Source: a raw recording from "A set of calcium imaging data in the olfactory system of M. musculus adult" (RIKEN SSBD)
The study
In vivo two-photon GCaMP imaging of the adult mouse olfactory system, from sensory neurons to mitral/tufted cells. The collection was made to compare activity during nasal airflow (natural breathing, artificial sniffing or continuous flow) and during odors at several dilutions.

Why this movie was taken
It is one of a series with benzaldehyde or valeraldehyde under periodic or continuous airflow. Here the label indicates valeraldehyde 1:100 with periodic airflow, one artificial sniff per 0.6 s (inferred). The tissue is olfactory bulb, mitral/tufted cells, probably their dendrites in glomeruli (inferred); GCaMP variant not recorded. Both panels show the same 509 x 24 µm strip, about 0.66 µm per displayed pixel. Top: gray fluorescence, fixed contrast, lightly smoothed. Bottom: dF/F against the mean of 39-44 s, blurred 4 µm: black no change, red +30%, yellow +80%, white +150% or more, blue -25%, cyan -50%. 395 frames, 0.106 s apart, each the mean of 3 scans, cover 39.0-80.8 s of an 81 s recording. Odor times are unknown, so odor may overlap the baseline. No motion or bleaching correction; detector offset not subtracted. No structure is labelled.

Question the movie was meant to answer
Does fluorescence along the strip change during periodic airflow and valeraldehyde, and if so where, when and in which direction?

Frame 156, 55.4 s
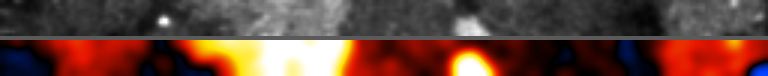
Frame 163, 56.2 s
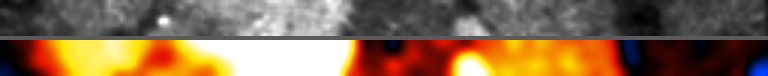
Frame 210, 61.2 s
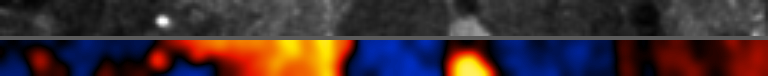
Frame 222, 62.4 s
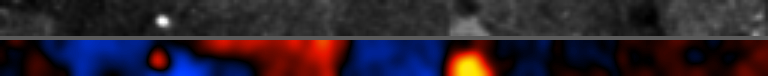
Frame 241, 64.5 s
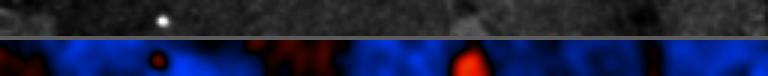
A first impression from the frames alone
Late, strong odor responder that pulses about half a cycle out of step with neighbours, only during odor. The frames show this structure dim until 55.1 s, then above 150% by 55.2 s, after the leading glomerulus, the tufts beyond the bright spot and those between the gaps had already risen. The notes record pulses about half a cycle from its neighbours during odor, repeated in a companion recording, and a return to the leader's phase at 67.0 s. A weakly driven glomerulus would be expected to be late and small. Strong but late suggests slower receptors, early feedforward inhibition followed by rebound, or a different cell class; these causes are inference. A phase shift specific to odor would let one sniff carry two opposed output times.

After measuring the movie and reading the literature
One odor flips a spot's sniff timing
One small spot in a mouse olfactory bulb, normally in step with its brightest neighbour on each sniff, pulsed almost half a sniff out of step in both trials with one odor (valeraldehyde) and in neither trial with another (benzaldehyde).

What could not be tested comes first: the cause. No receptor-input imaging, blocked inhibition, dilution series, z-stack, raw scans or stimulus times come with this record, and everything below concerns one structure, probably in one mouse.

The observation holds. The spot, about 22 um wide and cut by the strip edge, brightens with the leading glomerulus on clean artificial sniffs (1 and 10 deg apart). During the valeraldehyde response it sits 167 and 145 deg from it. Sniff by sniff, its core was more than 120 deg out of step in 7 of 7 odor sniffs in each of two trials; before odor, more than 90 deg in 0 of 15 and 2 of 15. In two benzaldehyde trials it responded about as strongly and was out of step in 0 of 14 sniffs. Its neighbours moved by no more than about 60 deg.

Could processing have made this? Traces are unclipped. Removing slow decay changes little, and a simulation of three-scan averaging plus a ten-fold slower decay shifts phase by only 18 deg on average. Tissue motion is larger in the valeraldehyde movies, which counts against me, but predicts only 5-8% of the signal in the spot's core. Movement in depth and a small change of focal plane between odors remain open.

Several results narrow the claim. Half a cycle is relative to the leading glomerulus; against the far region it is a quarter to 0.4 of a cycle. The far region also starts late, and the spot starts somewhat late with benzaldehyde while staying in phase, so late onset does not predict antiphase. The late phase persists for 2-3 sniffs after the leader stops pulsing in both valeraldehyde trials, then fades into noise in one; 'only during odor' is therefore not supported. Under continuous flow valeraldehyde gave a weak, uninterpretable ripple (4 of 7 sniffs). Another region may do something similar with benzaldehyde, so the spot may not be special.

A fixed cell class cannot be the whole answer, since the same spot is in phase with air and benzaldehyde. An odor-dependent delay of input, early inhibition from other glomeruli, or both is the best inference. The nearest paper I opened, PMC6597857, already shows odorant-specific inhalation timing in the same glomerulus; PMC8059884 gives input latencies of 192-451 ms, and PMC12236928 an inhibitory route. What is left is one counted example of a near-reversal at 0.6 s sniffs. The probable source paper, unread, has odor phase coding as its title subject. I call it a repeatable new case of a known kind.

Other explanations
1. Slow decay shifting the peak. Tested: removing decay of 0.3, 1 or 3 s leaves -165 and -145 deg; simulating an in-phase source with 2.5 s against 0.25 s decay shifts it by 18 deg on average, 37 at most. N decays slowly in benzaldehyde too, without offset. About 3%.
2. Display clipping or indicator saturation. Traces are unclipped; similarly bright benzaldehyde responses stay in phase. About 2%.
3. Sniff-locked motion. Against my reading: sniff motion is larger in valeraldehyde movies (x 1.18 and 0.92 px in odor, 0.44 and 0.26 before) than in benzaldehyde (0.47, 0.30). For it: motion times the local gradient predicts 0.0050 and 0.0035 in N's core, against 0.0655 and 0.0653 observed, about 5-8%. Axial motion was not tested. About 7%.
4. Glow or detector droop from the bright leader. The region between and the dark gap above N stay within about 20 deg of lead. About 2%.
5. Inhibition paced by that leading glomerulus. For: it is far brighter in valeraldehyde (0.49-0.55 against 0.15-0.23). Against: N stays late for the first 2-3 sniffs after lead's pulsing ends. Other glomeruli outside the strip remain possible.
6. A cell class with a fixed opposite phase. Excluded as the sole cause: in phase with air and with benzaldehyde.
7. Slightly different tissue sampled. Landmarks shifted by about 10 px between the benzaldehyde and valeraldehyde movies; a depth change is not excluded. About 8%. Against: N's outline and air phase match.

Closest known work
Nearest opened: PMC6597857 (Short and Wachowiak 2019; passages). Artificial inhalation with two-photon imaging; the same glomerulus shows odorant-specific inhalation-linked dynamics, and receptor-terminal latencies span 197-321 ms. Same: timing depends on site and odorant. Left as new here: one structure moving from in phase to near antiphase with its neighbours, at 0.6 s sniffs, for one odor of two. I saw no such reversal in the passages read; the full paper was not read.
PMC8059884 (passages): glutamate input onset 192-451 ms, glomerulus- and odorant-specific; enough for half a 0.6 s cycle. Different indicator, slow inhalations.
PMC12236928 (passages): early glomeruli suppress mitral/tufted cells of later ones for more than 180 ms; the inhibition route. Optogenetic probing.
PMC7378796 (passages): sniff-locked calcium in receptor neurons and mitral/tufted cells; no odor-specific reversal in the passages read.
PMC10957668 (passages): mitral and tufted cells fire at different respiratory phases; a fixed difference, unlike this.
PMC3610170 and PMC6325545 (passages): sniff-locked activity and sniff-phase models; no reversal in the passages read.

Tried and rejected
Averaging of 3 scans: simulated, it does not turn in-phase pulses into antiphase ones; raw 28 Hz scans were not available. Excerpting: starting at 39 s hides any earlier odor, but phase does not use the dF/F baseline. Spatial smoothing would mix N with in-phase neighbours and reduce the offset.
Dot-centroid motion was replaced by registration on the dark gap.
Post-odor phase drift as evidence of weaker drive giving later phase: dropped as a claim, since it is smooth only in 78, and single-sniff phases scatter in 79, 74 and 75.
Uniqueness of N: not claimed. With benzaldehyde the right-hand region shifts 167-175 deg against its own pre-odor clock at amplitude about 0.004, is about 100-110 deg from lead, then pulses strongly near 67-73 s; not pursued.

